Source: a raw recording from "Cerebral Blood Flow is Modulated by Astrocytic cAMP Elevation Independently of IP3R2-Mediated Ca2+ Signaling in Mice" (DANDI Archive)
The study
Astrocytes wrap the brain's blood vessels. The authors ask whether raising astrocyte cAMP changes vessel diameter, and whether calcium release through the IP3 receptor type 2 is needed. In test mice, astrocytes carry bPAC, an enzyme that makes cAMP under blue light.

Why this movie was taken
It is one of many recordings, from the control group compared with bPAC mice; what the controls express besides the indicator is not stated. Female C57BL/6j mouse, 11 weeks, ketamine-xylazine anaesthesia; somatosensory cortex from above, one-photon macroscope. Left: red astrocytic calcium indicator, brighter when calcium rises; vessels are dark, single cells are not resolved. Right: smoothed change from the first 14 s, -20% (black) to +20% (white), mid-grey none. A 25 ms blue-light pulse is expected at about 14 s, but its time is not stored in this file or clearly visible. The clip runs 0 to 89.4 s, 150 frames about 0.6 s apart, each averaging 3 raw frames (5 Hz), excerpted from a longer recording. Motion and bleaching are uncorrected; blood volume, movement and bleaching also change brightness. Spatial scale not recorded; orientation may be rotated or mirrored.

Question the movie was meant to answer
In a control mouse, does the astrocyte calcium signal change around or after a brief blue-light pulse, and if so when and where?

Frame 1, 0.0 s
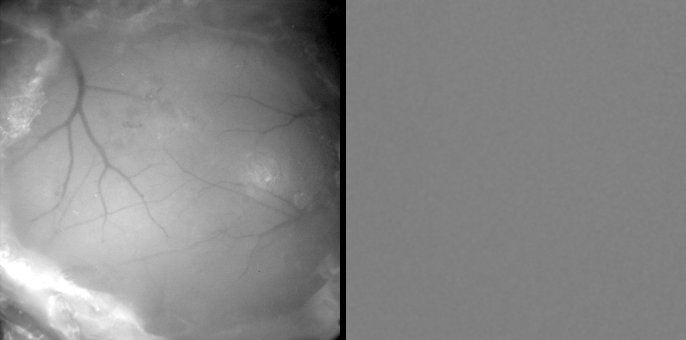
The astrocytes of this anaesthetised mouse's somatosensory cortex form a continuous sheet of territories whose endfeet wrap the arterioles, capillaries and venules. The pial vessels branching across the surface stand out dark because blood absorbs light and carries no indicator; the diffuse glow between them pools the calcium signal of many astrocytes, their somata, fine processes and endfeet together.

In astrocytes generally, Gq-coupled receptors such as those for noradrenaline drive IP3 production, and IP3 receptor type 2 releases calcium from the endoplasmic reticulum over seconds. cAMP is a separate messenger that may interact with that pathway and with vessel tone. In the test mice, bPAC makes cAMP under blue light; this control recording asks whether the pulse itself, through light, heat or arousal, moves astrocyte calcium. Ketamine-xylazine probably keeps spontaneous activity low, since xylazine suppresses noradrenaline release.

At this moment, before the expected pulse, the astrocyte network sits at its resting level: the change map is almost uniformly mid-grey, with no focal or spreading rise. That baseline includes this very period, so it shows only that calcium is near its own early average, not how high resting calcium is. The brightest patches, along the window margin, are probably tissue or bone rather than active astrocytes.

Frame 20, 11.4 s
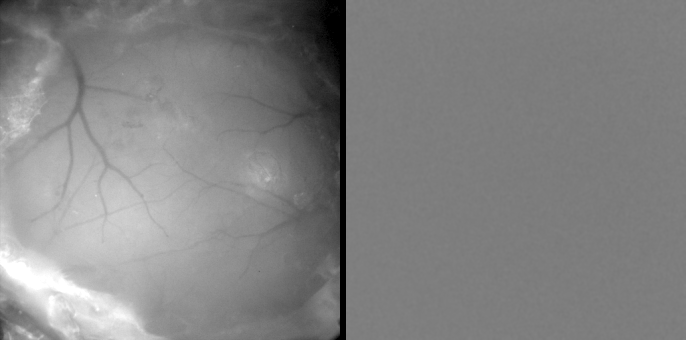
The astrocyte network shows no calcium event in the seconds before the expected pulse: no patch of cortex brightens, no wave crosses the field, and no vessel acquires a lasting bright border. The whole field does sag, however. It peaks about half a per cent above baseline near 3.6 s and lies about half a per cent below it by 11.4 s, in the cortex and, less strongly, at the window margins. So broad a drift, shared by tissue at the edge of the window, probably comes from bleaching, illumination or blood rather than astrocyte calcium, although a small fall in calcium cannot be excluded. The pial vessels keep their course and calibre; the largest one lightens very slightly near 2.4 and 9.0 s, by a few tenths of a per cent, and then recovers.

The absence of events fits low noradrenergic drive under ketamine-xylazine, although that cause is a guess. Small, unsynchronised calcium events in single processes could still be occurring, because one-photon pooling averages them away. The reference is therefore gently falling rather than flat, but a later rise of several per cent, lasting seconds, would stand out against it.

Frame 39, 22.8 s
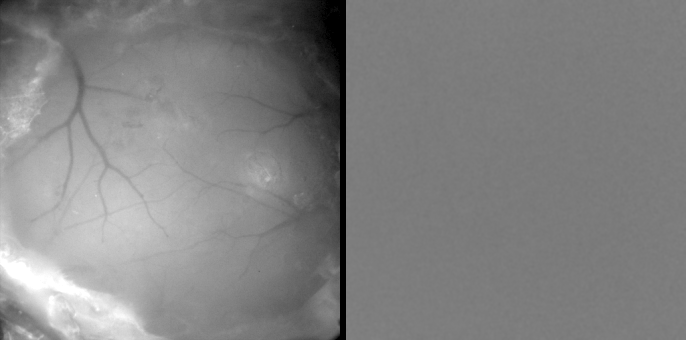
The astrocyte network shows no calcium response across the expected pulse time or in the roughly 9 s after it. The change map stays even mid-grey, with no patch, wave or vessel-lined brightening that outlasts the variation between neighbouring frames, and the pial vessels keep their calibre as far as this view resolves.

In awake mice, startle or arousal releases noradrenaline and can raise astrocyte calcium across the cortex within seconds. Nothing like that appears here, so if the pulse arrived on time, neither its light nor its heat set off a large, synchronised release from astrocyte stores. Anaesthesia probably blunts any arousal route, so this silence says less about an awake animal. Because the pulse cannot be seen in the frames, its delivery remains an assumption. Scattered events in fine processes could still be averaged away, and a slower response could still follow.

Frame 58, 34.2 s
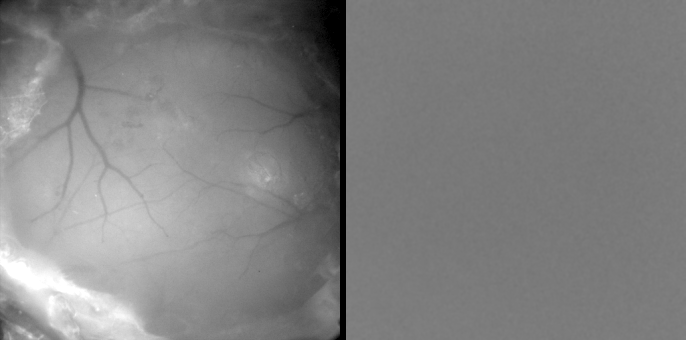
The astrocyte network remains without a calcium rise to about 20 s after the expected pulse, so the slower response left open earlier has not appeared by now. No patch, wave or sustained vessel-lined rise develops. The main event is a brief dip: the whole field, margins included, dims and recovers between about 26 and 28 s, with the central cortex losing up to about one per cent. A dip shared by tissue and window edge, over within about two seconds, is probably light-absorbing blood or illumination rather than a calcium fall. Apart from it, the centre drifts down slowly and lies about one per cent below baseline by 34.2 s, which is too small to call a calcium fall.

IP3-driven release in astrocytes usually builds and decays over seconds to tens of seconds, so much of the time in which a pulse-triggered, synchronised release would be expected has now passed quietly. The pial vessels also keep their calibre, giving no sign of a large vascular response. Small changes in arteriole diameter, or calcium events confined to single endfeet, would escape this view.

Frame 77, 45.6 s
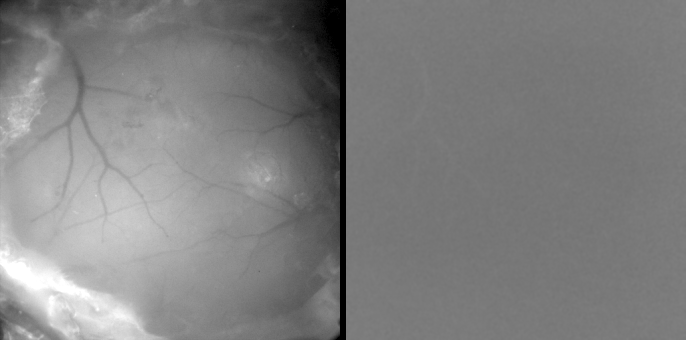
The astrocyte network stays without a calcium rise to about 31 s after the expected pulse, with no patch or wave of raised calcium in the cortex between the vessels. The central cortex lies about one per cent below baseline, which does not show a calcium fall.

The largest pial vessel and its branches lighten slightly against the surrounding cortex around 45 to 46 s, by about half a per cent along the trunk, and return to their previous level by 48 s. This is a stronger example of a flicker that the vessel has shown since the first seconds, recurring every three to seven seconds or so, and it is too brief for a sustained endfoot calcium rise. The whole dark lumen lightens, most at its middle, rather than a pair of borders where endfeet would lie, and the finer vessels across the field lighten faintly at the same time. The vessel keeps its calibre, and no sideways tissue shift accompanies the change. A brief fall in light absorption by the blood, through its oxygenation or red-cell content, is therefore the likeliest cause; breathing may drive it, and a small change in focus remains possible. Endfoot calcium is less likely, though this view cannot exclude it.

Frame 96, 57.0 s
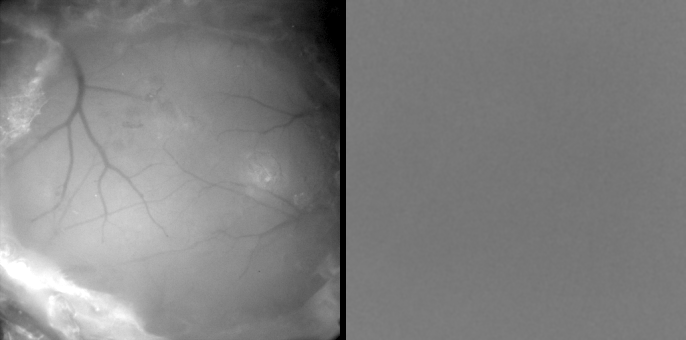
The astrocyte network stays without a calcium rise to about 43 s after the expected pulse, with no patch, wave or sustained vessel-lined rise. The slight dimming of the central cortex begins to steepen from about 48 s and reaches about one and a half per cent by 57.0 s, still too small to separate from bleaching or a little more light-absorbing blood.

The lightening of the largest pial vessel subsides by 48 s, returns weakly near 51.6 and 55.2 s, and is gone again by 57.0 s. This on-and-off recurrence, without any build-up, fits a changing amount or oxygenation of blood in the vessel better than endfoot calcium, which would more likely build and decay over seconds. Slow rhythmic changes in vessel tone upstream (vasomotion) or breathing sampled too slowly by the camera could both set such a rhythm, while the vessel's own calibre does not change. A late, synchronised release triggered by the pulse now looks less likely, while local events remain below what this view can resolve.

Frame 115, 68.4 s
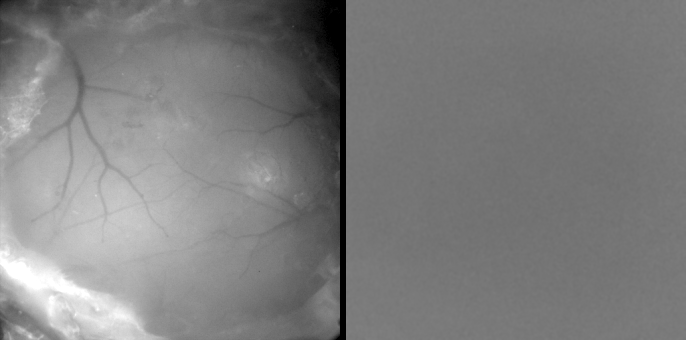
The astrocyte network stays without a calcium rise to about 54 s after the expected pulse, with no patch, wave or sustained vessel-lined rise. The central cortex continues to dim, from about one and a half to two per cent below baseline, and the margins dim by about half as much. A slow drift like this fits bleaching or a little more light-absorbing blood as well as falling calcium, so it is not evidence that the astrocytes changed.

The largest pial vessel lightens again at 58.8 s and, more strongly than at any earlier time, at 64.2 s, with a return to its usual darkness in between and by 66 s, so endfoot calcium is not building up there. Breathing under ketamine-xylazine in mice runs at about two to three cycles per second (PMC5290324), faster than this several-second spacing, so it would have to be undersampled by the camera to appear so slow. Slow vasomotion upstream needs no such undersampling, but the vessel shows no calibre change that would favour it.

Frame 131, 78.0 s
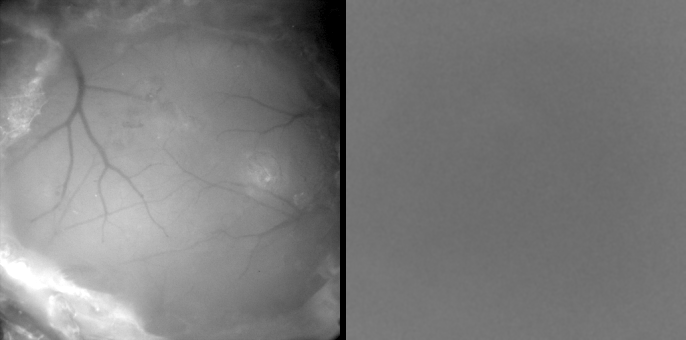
The astrocyte network still shows no calcium rise to about 64 s after the expected pulse: no patch, wave or lasting vessel-lined brightening develops. Instead, the signal continues its broad decline. The central cortex is now between two and a half and three per cent below baseline, clearly lower than at 68.4 s, while the margins have lost about one and a half per cent.

The decline has no clear onset at the pulse time, which argues against a pulse-evoked fall in calcium. Bleaching of the indicator probably contributes, but bleaching alone should slow with time, whereas this loss has run more than twice as fast since about 48 s as in the half minute after the expected pulse. Slightly more light-absorbing blood in the capillary bed, a change in illumination or focus, or a gentle fall in resting calcium could add to it, and one indicator channel cannot separate them. The largest pial vessel lightens faintly near 69.6 and 76.2 s but not at 78.0 s and keeps its calibre, so there is still no sign of lasting endfoot calcium or a large vascular response.

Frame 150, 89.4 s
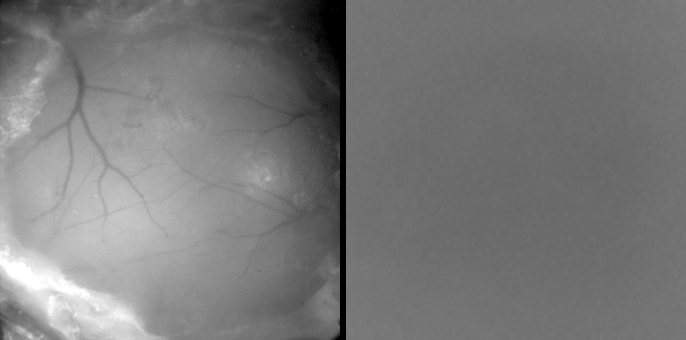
The astrocyte network ends the clip, about 75 s after the expected pulse, without a detectable calcium rise: no patch, wave or lasting vessel-lined brightening appears. The broad decline continues, from somewhat under three to just over three per cent below baseline in the central cortex, with about two per cent lost at the margins. Bleaching probably contributes, but the weaker loss at the margins could reflect uneven illumination or tissue that carries less indicator, and blood volume or resting calcium could also contribute.

The largest pial vessel lightens faintly near 81.6 and 85.2 s and then returns, so its endfeet still show no sustained rise, and the vessel keeps its calibre.

For this anaesthetised control, then, the pulse, if delivered on time, evoked no large, synchronised release of astrocyte calcium. That agrees with work in other mice without light-sensitive proteins, where blue light did not raise endfoot calcium (PMC5290324). One recording cannot exclude small local events, nor predict the awake response. It also does not test cAMP or IP3 receptor type 2.

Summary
Cortical astrocytes tile the tissue and wrap its vessels with endfeet. In astrocytes generally, noradrenaline and similar signals trigger IP3-driven calcium release over seconds, while cAMP is a separate messenger that may affect this release and vessel tone. Here the pooled indicator signal shows no astrocyte calcium rise at any time. The whole field sags by about one per cent from 3.6 to 11.4 s, before the expected pulse, and no patch, wave or lasting vessel-lined rise follows it at about 14 s. Ketamine-xylazine probably contributes by lowering noradrenergic drive.

Two weak changes appear. The central cortex dims gradually, to about one per cent below baseline at 34.2 s and about three per cent by 89.4 s, with less loss at the margins; the loss runs more than twice as fast after about 48 s as in the half minute after the expected pulse. Bleaching probably contributes but would not speed up alone, so more light-absorbing blood, illumination or lower resting calcium may add to it. The largest pial vessel and its branches also lighten briefly every several seconds from the start, most around 46 s and 64 s, without building up. The pial vessels keep their calibre.

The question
No calcium rise is detectable around or after the expected pulse, anywhere in the cortex. The 22.8 s frame, about 9 s after it, shows an even map, and the 45.6, 68.4 and 89.4 s frames show no delayed rise. A bPAC recording of the same study, viewed the same way, rises by about 30 per cent in the central cortex within about 7 s of the expected pulse, so a response of that kind would have been plain here. The dimming begins before the pulse, has no onset at it, and resembles that in other control recordings, so it is not evidence of a calcium response.

The movie answers partly. It argues against a large, synchronised, lasting response in this anaesthetised control, if the pulse arrived on time. It cannot confirm delivery, exclude small local events or a small fall in calcium, or test cAMP or IP3 receptor type 2.

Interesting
1. The brief lightening fills the lumen of the largest pial vessel and its branches, and the finer vessels across the field show it faintly at the same moments. No calibre change or sideways shift accompanies it. A shared change in blood absorption (oxygenation or red-cell content) fits best; a change in focus remains possible, and endfoot calcium fits poorly. Confidence that it is vascular is moderate. Reflectance imaging at two wavelengths and two-photon endfoot imaging would test it.

2. The lightening recurs mostly every three to seven seconds throughout, before the expected pulse as well as after it. This could reflect slow vessel-tone rhythms upstream or undersampled breathing. Confidence in either is low. Faster imaging with respiration and heartbeat recorded would separate them.

3. The dimming is stronger centrally than at the margins, and the same pattern appears in three other control recordings given this pulse, including one from this mouse. Uneven bleaching or less indicator at the margins is likely, but the faster loss after about 48 s is not explained by bleaching alone, and a rise in blood volume or fall in resting calcium is possible. Confidence is high for the pattern and low for a biological cause. No-pulse recordings, a calcium-insensitive red reporter and reflectance imaging of blood volume would test it.

